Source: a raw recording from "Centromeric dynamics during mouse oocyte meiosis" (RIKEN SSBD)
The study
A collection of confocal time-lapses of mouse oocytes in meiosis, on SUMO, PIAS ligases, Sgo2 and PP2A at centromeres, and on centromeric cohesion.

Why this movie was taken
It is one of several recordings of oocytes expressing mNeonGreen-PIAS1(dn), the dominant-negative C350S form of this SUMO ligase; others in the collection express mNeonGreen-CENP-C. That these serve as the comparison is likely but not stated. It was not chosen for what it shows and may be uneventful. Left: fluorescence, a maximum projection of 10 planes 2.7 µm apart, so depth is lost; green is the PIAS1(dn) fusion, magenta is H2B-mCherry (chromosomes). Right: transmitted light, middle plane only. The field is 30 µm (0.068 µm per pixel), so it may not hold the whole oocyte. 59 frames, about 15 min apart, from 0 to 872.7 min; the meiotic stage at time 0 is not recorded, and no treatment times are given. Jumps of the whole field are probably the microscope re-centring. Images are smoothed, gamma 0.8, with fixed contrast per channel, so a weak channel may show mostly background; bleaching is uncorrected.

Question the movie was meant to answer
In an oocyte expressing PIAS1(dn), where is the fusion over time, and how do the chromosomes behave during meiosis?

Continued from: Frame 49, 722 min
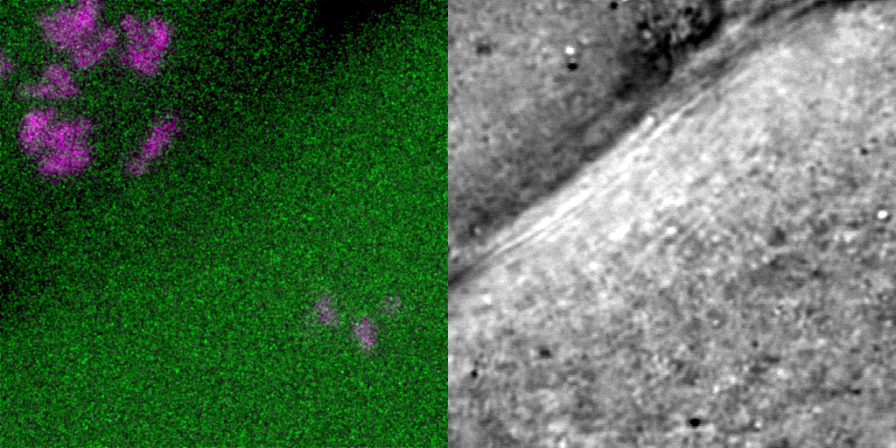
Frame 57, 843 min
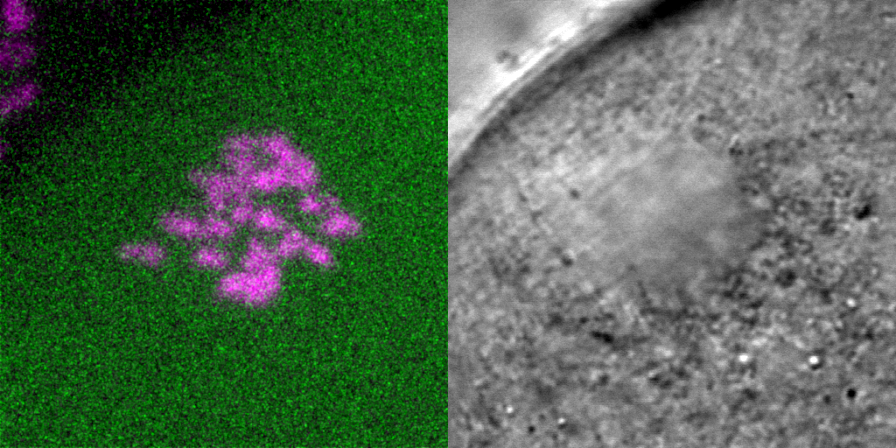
The oocyte is still in prometaphase II or an unsettled metaphase II, about 5 h after anaphase I. Its dyads are sharing an orientation but do not form a tight plate. The number of H2B-mCherry masses in view varies from a few to about a dozen through 767 min, but about 18–20 are visible by 797–828 min, close to the expected 20 dyads, confirming that the earlier disappearance was one of imaging depth.

At 828 min many elongated bodies lie nearly parallel across about 13 µm. By 843 min that order is looser, and one body that had lain at the group's edge since 813 min trails apart from it. A smooth, granule-free zone coincides with the chromosomes near the cortex, as expected for a second spindle excluding organelles, although no poles show. Kinetochore pulling from a developing bipolar axis probably orients the dyads, but a plate tilted toward the viewer could also look scattered. In other mouse oocytes congression ends about 2.5 h after anaphase I onset (PMC6680117), so these dyads are either late, have lost alignment, or form a plate seen obliquely.

Some bodies look small at 843 min, but separated sister chromatids cannot be distinguished from tilted dyads. A CENP-C oocyte in this collection also shows spread, parallel dyads hours after anaphase I, so loose alignment cannot be attributed to PIAS1(dn), which remains diffuse without chromosomal foci.

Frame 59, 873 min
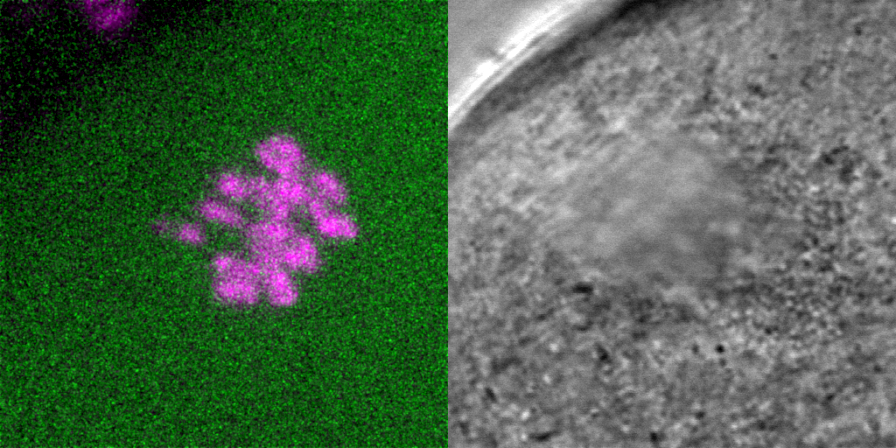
The oocyte ends the movie in late prometaphase II or an unsettled metaphase II, about 5.5 h after anaphase I. Its dyads are gathering modestly but still have no tight plate. The main H2B-mCherry group narrows from about 13.5 to 11 µm in one direction and stays near 12 µm in the other. Roughly a dozen masses remain distinguishable, so more dyads probably overlap. Kinetochore pulling in a developing spindle could draw them together, but a turning, tilted plate could look similar. The granule-free zone persists around them.

The outlying body persists: it stands about 2 µm clear of the group at 858 min and lies within about 0.5 µm by 873 min, so the group may be regaining it. Its two-lobed shape could be a dyad with sisters joined near the centromere or two separated chromatids; without a centromere marker, cohesion there cannot be judged.

No anaphase II is visible, as expected for an unfertilised oocyte. PIAS1(dn) remains diffuse, without chromosomal foci. This oocyte therefore completed meiosis I and entered meiosis II while expressing it, but whether alignment is impaired requires a comparison across many oocytes.

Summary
A mouse oocyte arrested in prophase I resumes meiosis when Cdk1 opens its nucleus. A spindle then orients the bivalents and separase frees the homologs, while protected centromeric cohesin should keep sisters paired. Here the germinal vesicle was intact at 0 min and broke down by 30–45 min, as the nucleolus shrank and nuclear PIAS1(dn) dispersed into the cytoplasm. Condensed bivalents spread out by 120–150 min, probably on a microtubule ball, and shared an orientation from 196 min, suggesting a bipolar axis. They were stretched from 301–316 min and formed a loose plate, about 11 µm wide, at 421–466 min, which respread by 512 min. Anaphase I followed at 527–542 min, about 8 h after breakdown, with a deep cleft; a separate polar body was confirmed by 647 min. Retained chromosomes clumped from 557 to 587 min, loosened at 602 min without re-forming a nucleus, and ended at 873 min in late prometaphase II or an unsettled metaphase II. The cytoplasmic PIAS1(dn) signal rose from breakdown onward. Microtubules and Cdk1 were not labelled.

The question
The movie answers the question partly. Localisation is clear at the large scale: PIAS1(dn) fills the germinal vesicle (0–30 min), disperses at breakdown (45 min), then stays diffuse while its cytoplasmic signal climbs several-fold (271, 391, 512, 873 min), without visible chromosomal or centromeric foci. A search that finds CENP-C foci easily in the comparison oocytes finds none here, though a small centromeric pool could be lost in the diffuse signal. The chromosomes condense, orient, segregate in anaphase I (527–542 min) and enter meiosis II (from 602 min), so this level of expression does not block meiosis I. The other recordings vary as much as this one: two more PIAS1(dn) oocytes divided about 6.5–8 h after breakdown and a third had not divided after about 13 h, while one CENP-C oocyte divided at about 6 h and another had not after about 13 h. With so few oocytes, no centromere marker and no proof of reduced SUMOylation, neither a PIAS1(dn) effect on alignment nor equal segregation can be shown.

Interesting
1. The oocyte divided without a visible tight plate: chromosomes respread at 512 min, then separated by 527–542 min. This could mean imperfect alignment, a permissive spindle checkpoint, or early anaphase stretching. A CENP-C oocyte divided from a plate nearly as loose (about 10 µm against 12 µm across its narrowest direction here), and PIAS1(dn) oocytes ranged from about 9 to 15 µm. Sgo2-deficient oocytes overstretch bivalents and biorient late (PMC3816256), so stretch may be the better readout. Confidence is moderate for the loose arrangement, low for cause. Test: blinded plate-width, interkinetochore and Mad2 measurements against wild-type PIAS1 and uninjected oocytes.

2. An outlying, two-lobed body lies at the edge of the meiosis II group from 813 min, stands about 2 µm clear at 858 min and is close again by 873 min. It could be an unaligned dyad or sisters separated after weak centromeric protection. Its presence is fairly sure, its identity uncertain. Test: kinetochore counts in chromosome spreads, with Sgo2 and Rec8 staining.

3. Diffuse cytoplasmic signal rises from 45 min to the end and appears weaker in the polar body. The three other PIAS1(dn) oocytes brighten likewise and two CENP-C oocytes do not, which favours continued translation of the fusion over autofluorescence, though display contrast differs between recordings. The oocyte may therefore be exposed to more of the dominant negative in meiosis II than just after breakdown. Confidence is high for the rise, moderate for translation, low for the polar-body difference. Test: mNeonGreen-only and uninjected oocytes, western blots and cycloheximide.

